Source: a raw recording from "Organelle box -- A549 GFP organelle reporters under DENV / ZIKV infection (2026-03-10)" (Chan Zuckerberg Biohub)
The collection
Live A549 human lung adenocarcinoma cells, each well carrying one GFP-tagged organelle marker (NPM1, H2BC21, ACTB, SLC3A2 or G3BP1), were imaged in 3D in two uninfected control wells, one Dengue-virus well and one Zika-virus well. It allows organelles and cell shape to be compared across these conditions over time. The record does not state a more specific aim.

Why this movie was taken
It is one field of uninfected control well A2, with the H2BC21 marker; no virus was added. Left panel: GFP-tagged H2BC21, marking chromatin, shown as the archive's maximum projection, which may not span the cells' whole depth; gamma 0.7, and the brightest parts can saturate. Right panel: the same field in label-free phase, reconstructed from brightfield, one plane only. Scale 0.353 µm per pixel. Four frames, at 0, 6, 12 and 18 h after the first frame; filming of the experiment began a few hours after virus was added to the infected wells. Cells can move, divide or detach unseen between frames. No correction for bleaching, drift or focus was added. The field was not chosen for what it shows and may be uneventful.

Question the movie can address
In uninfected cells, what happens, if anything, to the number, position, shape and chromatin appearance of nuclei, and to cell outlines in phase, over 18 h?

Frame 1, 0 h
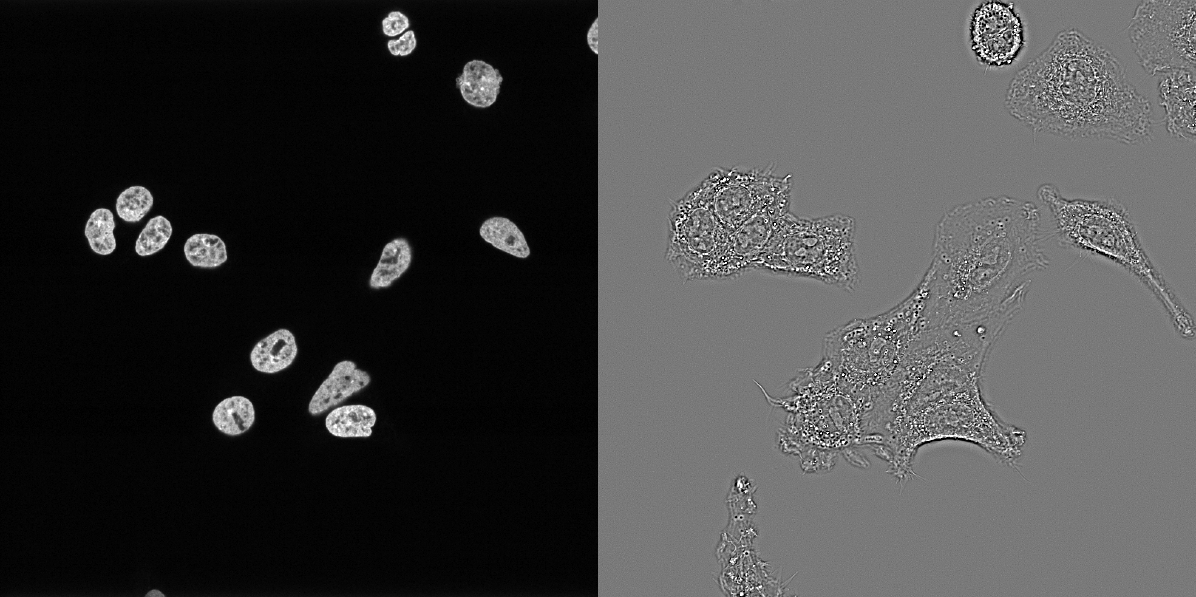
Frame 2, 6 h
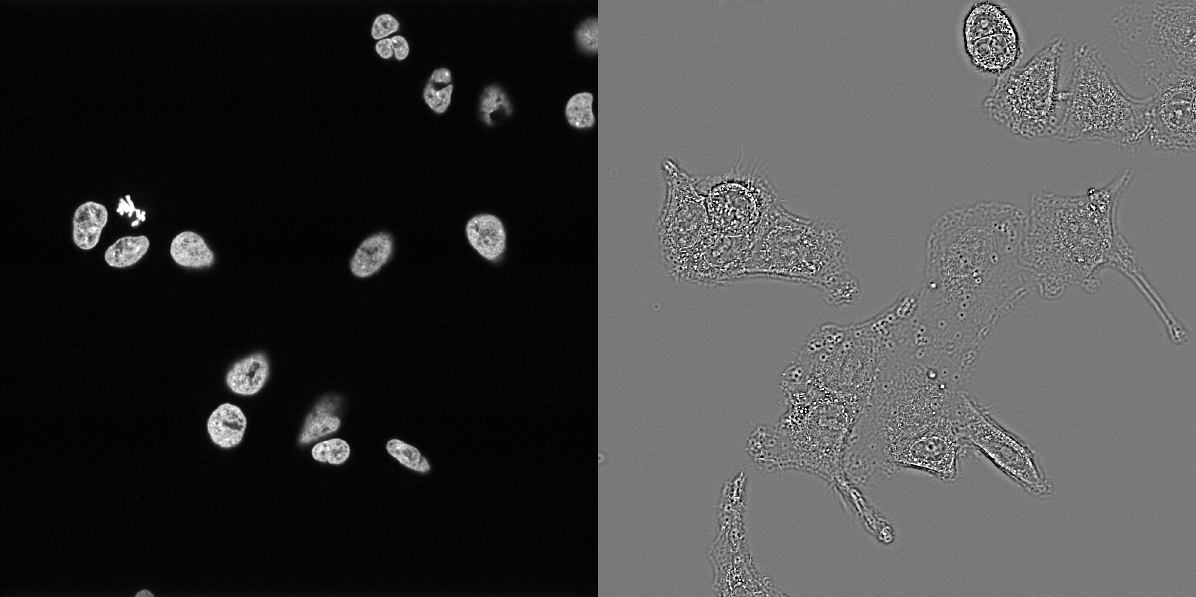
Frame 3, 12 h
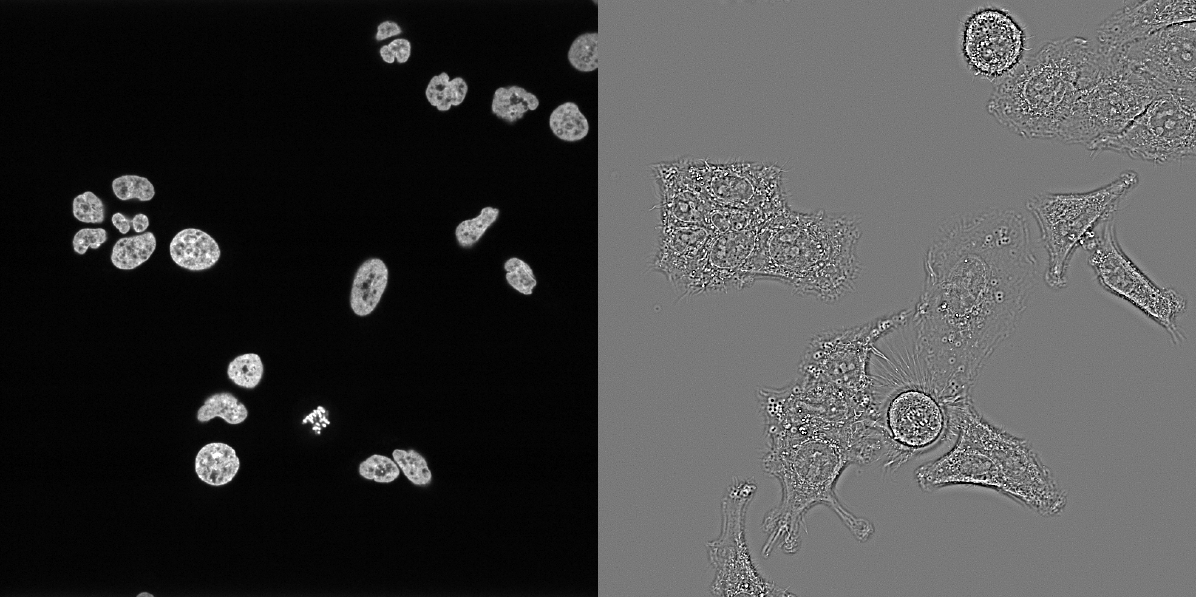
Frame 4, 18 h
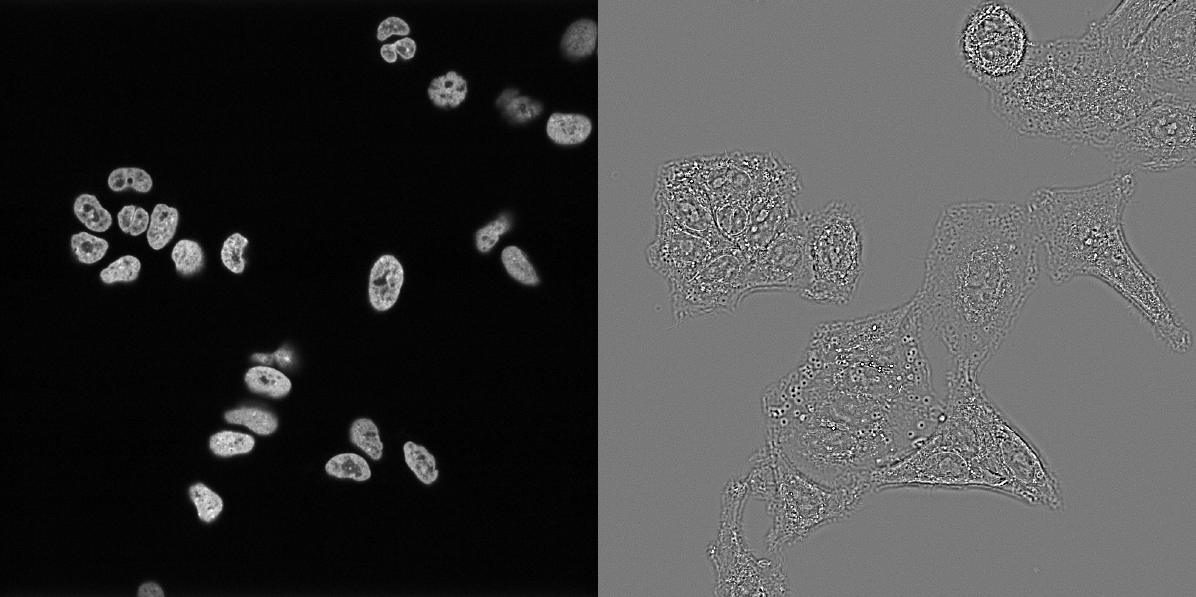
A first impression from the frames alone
A suspected faulty mitosis leaves one daughter with two small growing nuclei and the other with a bilobed, holed nucleus. Seen: scattered condensed clumps without a plate at 6 h; at 12 h one notched nucleus and two very small ones on that site; at 18 h the small pair is larger and pressed together, and the notched nucleus is bilobed with a small sharp hole at its waist. The notes record nearly equal total H2B signal on the two sides at 18 h. Inference: chromatin was shared about evenly but gathered badly into nuclei, so the fault may lie in mitotic exit or nuclear envelope assembly around a bent or split chromosome set. Both probable sisters are misshapen, which hints at a shared cause. Both small nuclei enlarging argues that they import protein and are not inert fragments.

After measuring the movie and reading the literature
Deeply lobed sister nuclei after one cancer-cell division
After one uninfected lung-cancer cell probably divided, one daughter's nucleus was pinched into two lobes and the other's was bean-shaped with a small dark spot, and similarly indented new nuclei followed 7 of 11 other divisions measured, so the event needs no special failure.

The tests that would show a mitotic-exit fault were not possible: anaphase, envelope, import and full z are absent. What follows is one event, judged against other divisions.

A tight island of four uninfected A549 cells shows one rounded cell with condensed chromatin at 6 h. At 12 h a notched nucleus and two small H2B-positive bodies occupy its site; at 18 h the small bodies are pressed together and the notched nucleus is bilobed with a 2 µm dark spot. The other three cells account for the other six nuclei, and the left mother's H2B total of 664 matches 365 + 309 in her daughters. Sisterhood remains inferred, and a three-way division is not excluded.

'Two nuclei' is not established. A bridge reaches 80-92% of lobe intensity at mid-height at 12 h, and one phase outline with an internal line surrounds the pair at 18 h. One deeply cleft nucleus is my preferred reading.

Equal sharing holds at 18 h (286 and 286) but was 0.74 at 12 h. The pair's 30% growth lies within that of two neighbouring new sisters, 19% and 32%, and does not single out import. 'Both sisters misshapen' is weak at 12 h: the notched one has ordinary solidity, 0.956.

The dark spot has a bright rim and lies beside the notch, but ranks 12th of 524 dark regions and is bright in phase, as nucleoli are. Hole or nucleolus remains open.

Indented daughters are common: 7 of 11 other measured divisions, 9 of 22 daughters, had solidity 0.92 or less. The cut-off was post hoc, selection was unblinded, and an excess over non-dividing nuclei was not shown. Against calling this case wholly ordinary, the pair's 0.830 was matched in only 3 of 11, one out of focus and one from a misshapen mother. Both DENV_4 divisions were smooth. Lobes seemed to soften in B2_14 and B2_0 but persisted in another main-movie division.

Could processing create it? The maximum projection could join two close nuclei or overlay lobes from different heights, and could hide a partial hole; saturation and a single frame make the 6 h figure uninterpretable as an error. Fading (median 0.46 to 0.39) affects totals. None readily explains away the two-lobed shape, present in two frames.

The record reports nothing of this and has no paper. The nearest paper opened, PMC7072206, shows induced doughnut nuclei after mitosis; lobulation (PMC4350100) and toroidal nuclei (PMC10822581) are also known. Only a spontaneous single example is left as new.

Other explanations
1. True binucleate daughter from separated chromosome groups (about 25%). For: two lobes at 12 h, internal line at 18 h, low solidity. Against: strong bridge. A projection can merge close or overlapping lobes, so this is not excluded.
2. Three-way division (about 10%). For: arm-like 6 h figure, totals 367/143/130. Against: the small bodies stay paired in one outline and their sum equals the sister at 18 h.
3. Crowding or interphase shape change (about 5% alone, may contribute). For: a nucleus near (398,45) keeps a cleft with no division seen. Against: its cell is round and may be abnormal, so it is a weak control.
4. Nature of the spot, judged separately: through-hole or infolding about 55%, nucleolus about 45%. For nucleolus: phase inside is bright, 164, like nucleoli at 141 and 150 and unlike chromatin at 107. For hole: darker than the neighbouring nucleolus, sharply round, bright rim, next to the notch. Most dark regions are bright in this granular single plane, so phase does not decide.
5. Projection, focus or saturation: see full report.

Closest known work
Nearest opened: PMC7072206 (passages opened). Excess TPX2 in RPE-1 gives doughnut-shaped chromatin from telophase and doughnut-shaped nuclei after mitosis. Same: possible holed nucleus after mitosis. Differs: induced; here the through-hole is unproven and the spot was not seen at 12 h. Left as new: only a spontaneous example in A549, with an unproven hole.
PMC10822581 (passages opened): toroidal nuclei as a chromosomal-instability marker, detected in 80% of screened lines; small voids and holes beside the envelope are listed as error sources. Same: apparent void. Differs: single unproven case.
PMC4350100 (passages opened): YB-1 knockdown in HeLa gives nuclear lobulation attributed to faulty envelope reassembly. Same: lobed nuclei after division. Differs: knockdown.
PMC7289584 (passages opened): review on forming a single nucleus per daughter; background.
PMC10308086 (passages opened): excess lamina held in folds that smooth on spreading; supports ordinary shape change only in general.
PMC2851613 (opening; keywords in a check matched only references): micronuclei and buds under hydroxyurea in HeLa.
PMC13258145 (opened by keyword, no match): not used.

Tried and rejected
Phase as a hole-versus-nucleolus test: not decisive. Watershed of the 18 h pair failed (642/128 px); a manual cleft line gave 50 and 48 µm2. Blur model: edge sigma scattered (0.13-0.53 px), so the bridge is not proof of connection. First solidity and bottom-hat survey too unspecific. Daughter survey: post-hoc cut-off, unblinded; at a stricter cut-off of 0.91 or less it is 5 of 22 daughters against 40 of 328 nuclei overall, which include mothers, daughters and merged objects, so an excess over other nuclei is not established. Saturated mitotic total not used. ZIKV_5, ZIKV_4, DENV_8 and DENV_0 not opened (five-movie limit).

